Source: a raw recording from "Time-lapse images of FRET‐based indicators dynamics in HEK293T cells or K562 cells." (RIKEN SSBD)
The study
The dataset concerns FRET-based indicators of binding between clustered protocadherins, cell-surface adhesion proteins involved in neuronal self-recognition. The collection compares original with optimized linkers, and matched with mismatched protocadherin pairs, by bleaching the acceptor at donor-acceptor cell contacts.

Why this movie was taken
It is one recording of the matched pair with optimized linkers. Two separately transfected populations of live human HEK293T cells were mixed and imaged 24 h later: one expresses mouse γB2 with the donor mTurquoise2 in EC1, the other γB2 with the acceptor Venus in EC5. Both lack the intracellular domain. Both panels show the same 27.6 x 7.2 µm field: top, cyan, donor (405 nm excitation); bottom, yellow, acceptor excited directly at 515 nm, not a FRET channel. Single confocal plane, 60x, 60 frames about 1.05 s apart, 0 to 61.9 s. Between frames 10 (9.4 s) and 11 (10.6 s), a brief full-power 515 nm pulse was aimed at an undrawn 2.8 µm circle, about 86% from the left and 37% from the top of each panel. Lightly smoothed, enlarged 3x (0.046 µm per pixel); fixed contrast per channel; no drift or fading correction; the brightest donor pixels saturate. No EGTA; temperature unknown.

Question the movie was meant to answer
Does donor signal at the contact change when the acceptor is bleached, and if so, where and when?

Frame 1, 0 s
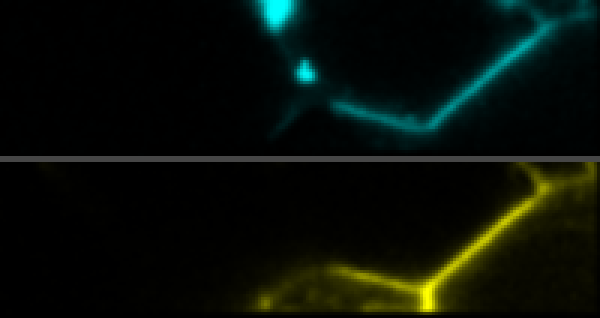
ΓB2 protocadherin is concentrated along the border between neighbouring HEK293T cells, where molecules from the two cells can bind. In other structural work, clustered protocadherins pair antiparallel across the gap through EC1-EC4, so EC1 of one molecule lies near EC4 of its partner. A donor in EC1 and an acceptor in EC5 should therefore come close enough for FRET only when γB2 binds in trans. Without their intracellular domains, the proteins are reduced to adhesion, and probably reach the surface more readily.

mTurquoise2 and Venus trace the same slanted contact and its shallower continuation, so a donor cell appears to sit above two acceptor cells. Those two seem to meet at the short, strong Venus-only branch, where γB2 from both would contribute acceptor without donor. The compact, saturated mTurquoise2 deposits have no Venus counterpart; they are probably donor-donor contact or clustered protein, and cannot report this binding.

The pulse will hit the upper half of the slanted contact. If Venus is quenching bound donors there, destroying it should brighten mTurquoise2 at that stretch, leaving the rest of the contact as a reference. For now the contact is intact and unbleached; overlap shows that both partners are present, not yet that they are bound.

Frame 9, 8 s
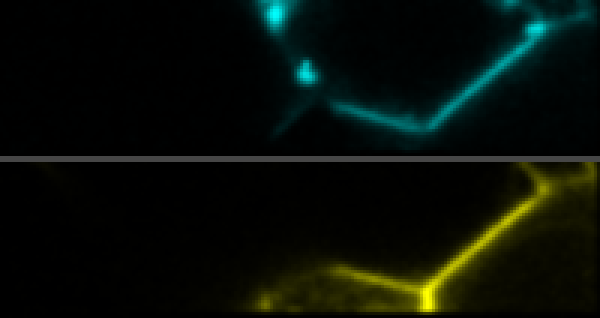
The contact itself holds steady before the pulse: mTurquoise2 and Venus keep nearly the same strength along both stretches, giving a stable baseline for trans-paired γB2.

One local event breaks this. Within about a second, at 8 s, a compact mTurquoise2 spot appears at the upper end of the slanted contact, just on the donor-cell side of the corner, while Venus there does not change. Because the acceptor is still intact, this cannot be release from quenching. It is probably a donor-γB2 vesicle or cluster moving into the focal plane, since new synthesis or gradual gathering of membrane protein would be slower. The spot lies near the edge of the coming target, so any later donor gain right there could be mistaken for unquenching.

The large donor deposit away from the contact also shrinks and dims, much more than the contact does. It is probably moving or leaving focus, perhaps with some donor fading, making it a poor reference.

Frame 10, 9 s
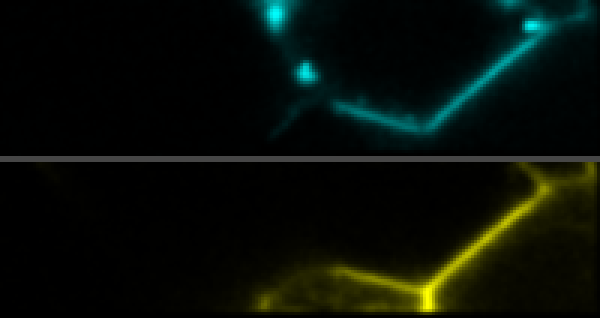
The γB2 contact is unchanged in this last frame before the pulse. mTurquoise2 and Venus hold their strength and position along both stretches, so whatever quenching exists here is at steady state. A donor change in the next frame, about a second later, can therefore be judged against a flat baseline on the slanted contact. The shallow one is a slightly poorer reference, because a small donor bump has just appeared against its donor-cell side with no matching Venus change, probably another vesicle or cluster.

The brighter donor spot at the upper corner shifts about 0.3 µm into the donor-cell side and tightens, while Venus at the corner stays put. γB2 held in trans should move with its acceptor partner, so this favours the earlier reading of a mobile donor vesicle or cluster. One step cannot tell transport from diffusion or a small focus change, nor show whether the spot is inside the cell or on its surface. It still lies close to the target's edge, so the mid-part of the slanted contact is the safer place to look for unquenching.

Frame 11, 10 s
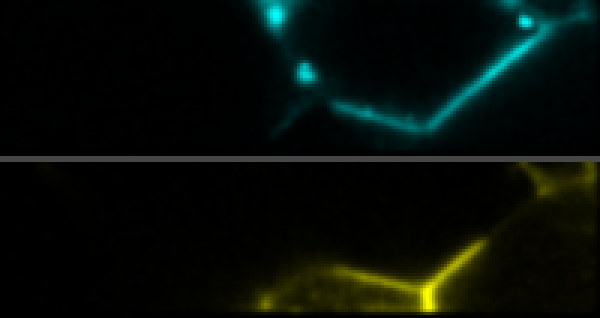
Bound γB2 donors are released from quenching: where the pulse destroys nearly 90% of Venus, along about 3 µm of the upper slanted contact, mTurquoise2 brightens by about 30% within the same roughly one-second step. The lower slanted stretch keeps most of its Venus and gains only 1-2% donor, and between them the donor gain tapers where Venus loss tapers. This local match argues against focus or lamp changes and is what FRET predicts. Since donor and acceptor come from different cells, it supports trans pairing that brings EC1 near EC5 across the gap. Two optical alternatives remain: conversion of Venus into a cyan-emitting product, or direct photoactivation of the donor by the pulse. In cells with CFP or Cerulean but no acceptor, yellow-exciting light alone raised cyan signal by about 10-15% (PMC3072413), less than the rise here, though mTurquoise2 may differ. The mismatched pair would help test both.

Venus ends abruptly at the lower edge of the bleached stretch, so acceptor γB2 has barely mixed along the contact yet. One second is too short to tell binding from ordinary slow diffusion. Venus at the upper corner is only partly lost, by a little under half.

Two donor spots move independently. The corner spot travels about 0.3 µm farther from the contact, and the small bump beside the shallow contact is now a bright point on the line. Neither explains the gain along the bleached stretch.

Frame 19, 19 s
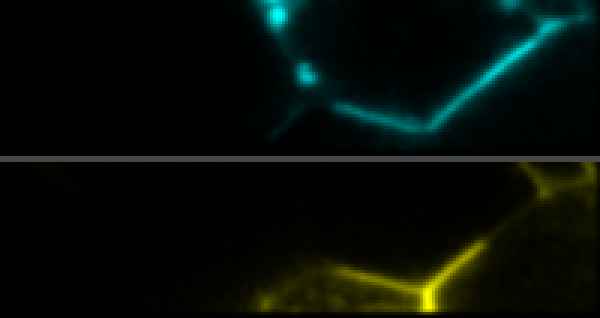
The γB2 contact holds its post-bleach state for nearly 9 s: mTurquoise2 stays bright along the bleached stretch without measurable fading, while Venus there does not return. The step at 10 s is therefore lasting, as expected when the acceptor is permanently destroyed, although a stable photoproduct would persist too.

The lower edge of the Venus gap keeps the same position and width. Freely diffusing membrane proteins typically spread 1-2 µm in this time, which would have blurred it, so acceptor γB2 is largely immobile here. Trans binding, probably with cis assembly into a lattice, would explain this: in transfected HEK293 cells, γB4 without its intracellular domain forms an ordered zigzag array between the membranes (PMC11830823).

The donor spot reverses: from about 12 to 16 s it travels roughly 1.4 µm back to the upper corner. It then overshoots, smearing for about 1 µm along the short branch beyond the corner at 17-18 s and almost disappearing, before donor brightens at the corner again by 19 s. The steady run suggests vesicle transport. The smear could be fast movement, brief spreading on the membrane or loss of focus. Venus at the corner barely changes, so this donor gain is cargo, not unquenching. On the shallow contact the small donor spot slides about 1 µm toward the lower junction and fades by about 15 s.

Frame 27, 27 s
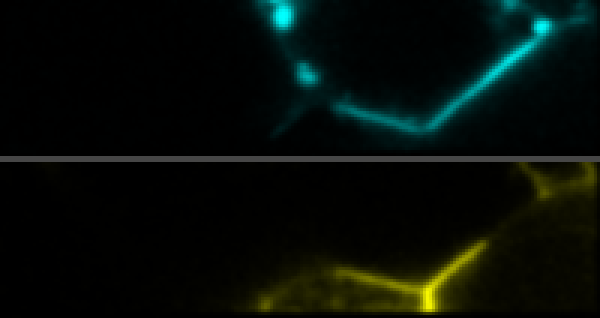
The γB2 contact keeps its post-bleach state to about 17 s after the pulse. mTurquoise2 stays bright along the bleached stretch, and Venus there shows no recovery; its faint remnant, if anything, dims. The lower edge of the Venus gap has neither moved nor visibly softened, which strengthens the case that acceptor γB2 is held in place, probably by trans binding and cis assembly. Fresh acceptor is not replacing the bleached molecules, so nothing restores quenching.

At the upper corner, the donor spot is compact again by about 20-21 s, then stays nearly still through 27 s. The smear at 17-18 s was therefore probably not complete fusion, since released cargo would be expected to stay spread; a brief excursion followed by docking, tethering or a retained cluster fits better, though this need not be the same spot. Venus beside it does not drop, so the brightening is still not unquenching.

The large donor deposit away from the contact recovers only a little, to about four fifths of its starting signal. A partial return cannot come from bleaching, so movement or focus contributes, but some lasting loss is not excluded.

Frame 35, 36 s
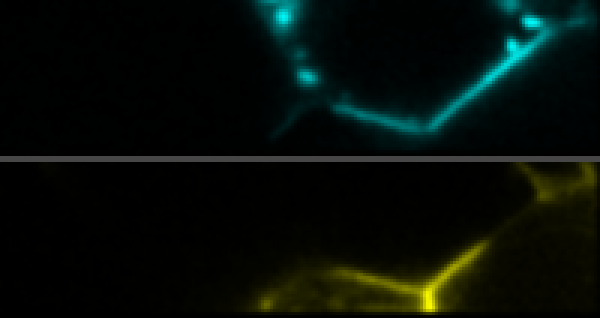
Donor γB2 traffic picks up beside the upper contact, while the contact itself keeps its post-bleach state. The corner spot blurs into the end of the contact at about 31-33 s, then by 36 s it is again compact and about 0.5 µm from its 27 s position, on the donor-cell side. Lasting docking, favoured at 27 s, now looks less likely than brief contact by a mobile vesicle or cluster.

A second donor spot, faint from about 30 s, becomes bright by 35 s and touches the bleached stretch by 36 s. It seems to come from the donor-cell interior, so delivery or entry into focus fits better than budding from the contact, though its track is incomplete. With Venus bleached here, its absence cannot rule out acceptor partners in the spot. Donor gain right there is cargo, not further unquenching.

About 26 s after the pulse, Venus has not clearly recovered and its gap edge stays sharp, so acceptor γB2 remains held in place.

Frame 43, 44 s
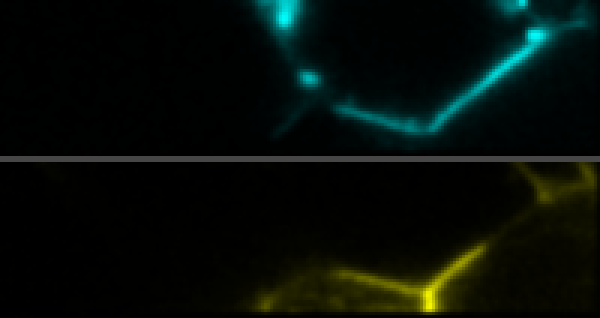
Donor γB2 is probably delivered into the bleached contact by membrane fusion. The second spot, touching the line at 36 s, sinks into it by 37 s, then flattens into a streak that lengthens along the contact from about 0.7 µm to about 1.3 µm by 41-42 s and blends in by 44 s. From 37 to 41 s the streak widens while its total extra donor signal stays about constant, as expected if cargo spreads along the membrane; a vesicle simply leaving focus should dim without stretching. The streak also drifts about half a micrometre toward the lower stretch, so sliding or flattening of an unfused carrier remains possible.

This spread contrasts with the Venus gap, whose edge has not visibly moved. The newly arrived donors are probably not yet held by partners, whereas the existing acceptor is. With Venus destroyed here, the movie cannot show whether they bind. By 44 s almost all the local excess has gone, so the cargo has thinned along the membrane or left the focal plane.

The corner spot behaves differently: it returns to the upper end of the contact by about 41 s and stays compact through 44 s, as in its earlier visits, with no matching Venus change. Contact alone therefore does not mean fusion. Another donor spot appears at the field's edge on the donor-cell side from about 42 s, so traffic continues.

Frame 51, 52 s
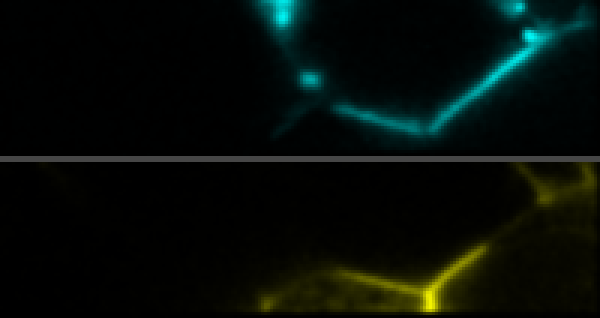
ΓB2 at the contact stays in its post-bleach state about 42 s after the pulse. Venus does not refill the bleached stretch and its gap edge has not visibly moved, while mTurquoise2 remains brighter there than on the lower stretch that kept its acceptor. Venus that escaped the pulse has faded slowly, by about a tenth to a seventh on the lower stretch and on the Venus-only branch. Loss in both places points to bleaching by the imaging light rather than acceptor mixing into the gap.

The donor delivered earlier no longer stands out as a streak, so it has probably thinned along the membrane or left focus. The bleached stretch is now only a few percent brighter than just before that delivery, and the lower stretch has risen just as much. Delivered cargo therefore adds little measurable signal, and the lasting donor gain is mostly the step at 10 s.

The corner spot stays at the contact's upper end through about 49 s, then by 51-52 s shifts roughly 0.2 µm toward the donor-cell side. It leaves compact, and Venus at the corner hardly changes, so this fits another visit by a mobile vesicle or cluster without full fusion. The newer donor spot creeps inward from the field's edge toward it.

A small donor bump that entered the outer end of the shallow contact at about 44 s slides roughly 1 µm along it and fades by 47 s, while Venus there stays nearly steady. It was probably passing cargo, not a change in binding.

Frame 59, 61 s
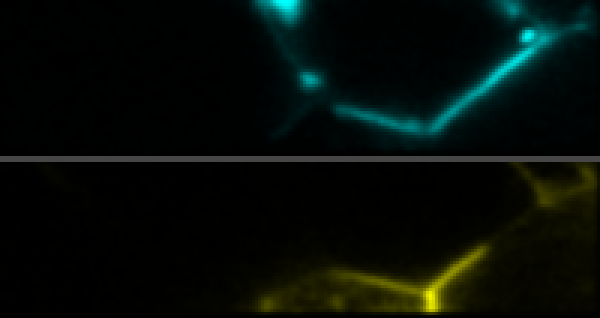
ΓB2 at the contact ends the movie in its post-bleach state. About 51 s after the pulse, the Venus gap has not refilled and its lower edge is as narrow as just after the pulse, although free membrane diffusion would typically have carried acceptor several micrometres by now. Stable trans binding, probably reinforced by cis assembly, remains the best explanation. mTurquoise2 is still stronger along the bleached stretch, at about its level before the second spot arrived there. That lasting gain follows from the local step at 10 s rather than from later delivery. This recording alone cannot exclude a photoproduct or direct photoactivation of the donor; the mismatched pair is needed for that.

Traffic continues on both sides. The corner donor spot separates slightly from the contact by 57 s, leans back toward it at 60 s, then is compact again at 61 s, so it is probably confined or tethered nearby without full fusion. The newer donor spot comes fully into view and is brightest at about 56-57 s, then dims within about two seconds without reaching the contact, probably by leaving focus. A small Venus spot inside the left acceptor cell, faint at the same place through most of the movie, brightens from about 58 s. It has no donor counterpart and is probably an acceptor vesicle or other internal compartment that moved a little in focus or gained cargo.

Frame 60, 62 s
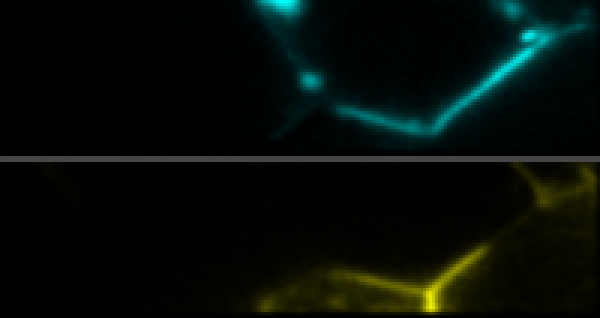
ΓB2 at the contact does not visibly change in this last one-second step. The Venus gap keeps its abrupt lower edge with only a faint remnant inside it, and mTurquoise2 stays stronger along that stretch than on the lower part that kept its acceptor. Bound acceptor is therefore still neither mixing along the membrane nor being replaced about 51 s after the pulse.

The corner donor spot flattens slightly but stays beside the contact's end, no more than its usual jitter, so it still looks tethered or confined. The Venus spot in the left acceptor cell fades a little, no more than its usual fluctuation.

Overall, the donor did rise where and when the acceptor was destroyed, by about 30%, as expected if matched γB2 binds across the gap. That gain lasted without measurable loss, and donor cargo disturbed it only for a few seconds near 36-44 s. The movie shows this for one contact only.

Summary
ΓB2 on neighbouring HEK293T cells can bind across the gap, which should bring donor mTurquoise2 in EC1 near acceptor Venus in EC5. From 0 to 9.4 s the contact held a steady baseline with both partners present, apart from a mobile donor spot that appeared near the upper corner at 8 s. By 10.6 s the pulse had destroyed nearly 90% of Venus along about 3 µm of the upper slanted contact, and mTurquoise2 rose there by about 30% within the same step, as expected if bound donors lost their quencher. Venus did not refill the gap by 62 s, and its lower edge did not widen, so acceptor γB2 barely mixed along the membrane, probably because trans binding and cis assembly hold it. Venus that escaped the pulse faded slowly under imaging. Donor cargo kept moving: the corner spot made repeated visits to the contact, and at 36-44 s a second spot flattened into the bleached stretch, probably by fusion. Its extra signal was nearly gone by 44 s, so the donor gain that lasted to the end is mostly the original step.

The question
Yes, the donor signal changes. mTurquoise2 brightens by about 30% along the bleached upper slanted stretch between 9.4 and 10.6 s, and remains brighter to 62 s. The lower slanted stretch, which keeps most of its Venus, gains only 1-2% at that step, and the donor gain tapers where Venus loss tapers. The shallow contact shows only a small passing donor spot. The movie answers where and when clearly, but answers why only partly. Unquenching of trans-bound donor fits best. A cyan-emitting Venus photoproduct is possible, and so is direct photoactivation of the donor, which raised CFP or Cerulean by about 10-15% without any acceptor elsewhere (PMC3072413). Other recordings in the dataset weigh against either explaining everything: measured over the whole bleached contact, donor rose 26% here and 30-51% at three more optimized-linker contacts, but only about 16% at two original-linker contacts with similar Venus loss. The mismatched pair is still the direct control. Cargo disturbs donor levels locally and briefly, and the corner spot's changes are not evidence of FRET.

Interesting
1. The Venus edge stays equally sharp for about 51 s after the pulse, suggesting that γB2 is immobilised, probably in a trans/cis lattice like the ordered array formed by γB4 without its intracellular domain (PMC11830823). I am confident that it mixes little and moderately confident of the cause. Compare recovery at contacts and on free membrane, with trans- or cis-binding mutants, or after EGTA.

2. The second donor spot spreads to about 1.3 µm along the contact by 41-42 s, its total signal holding nearly constant to 41 s before it disappears, suggesting that newly delivered γB2 moves before partners capture it. Confidence is moderate for fusion and low for later capture. A pH-sensitive tag on γB2 would show fusion; photoactivating new donor beside unbleached acceptor would test capture.

3. The corner donor spot travels about 1.4 µm to the contact at 12-16 s, smears about 1 µm past the corner at 17-18 s, is compact at the corner again by 20-21 s, then leaves and returns. It could be a tethered carrier or endosome visiting a preferred site. Confidence is moderate for mobile cargo and low for its identity, or for its being one spot throughout. Use Rab markers, nocodazole and fast volume imaging.

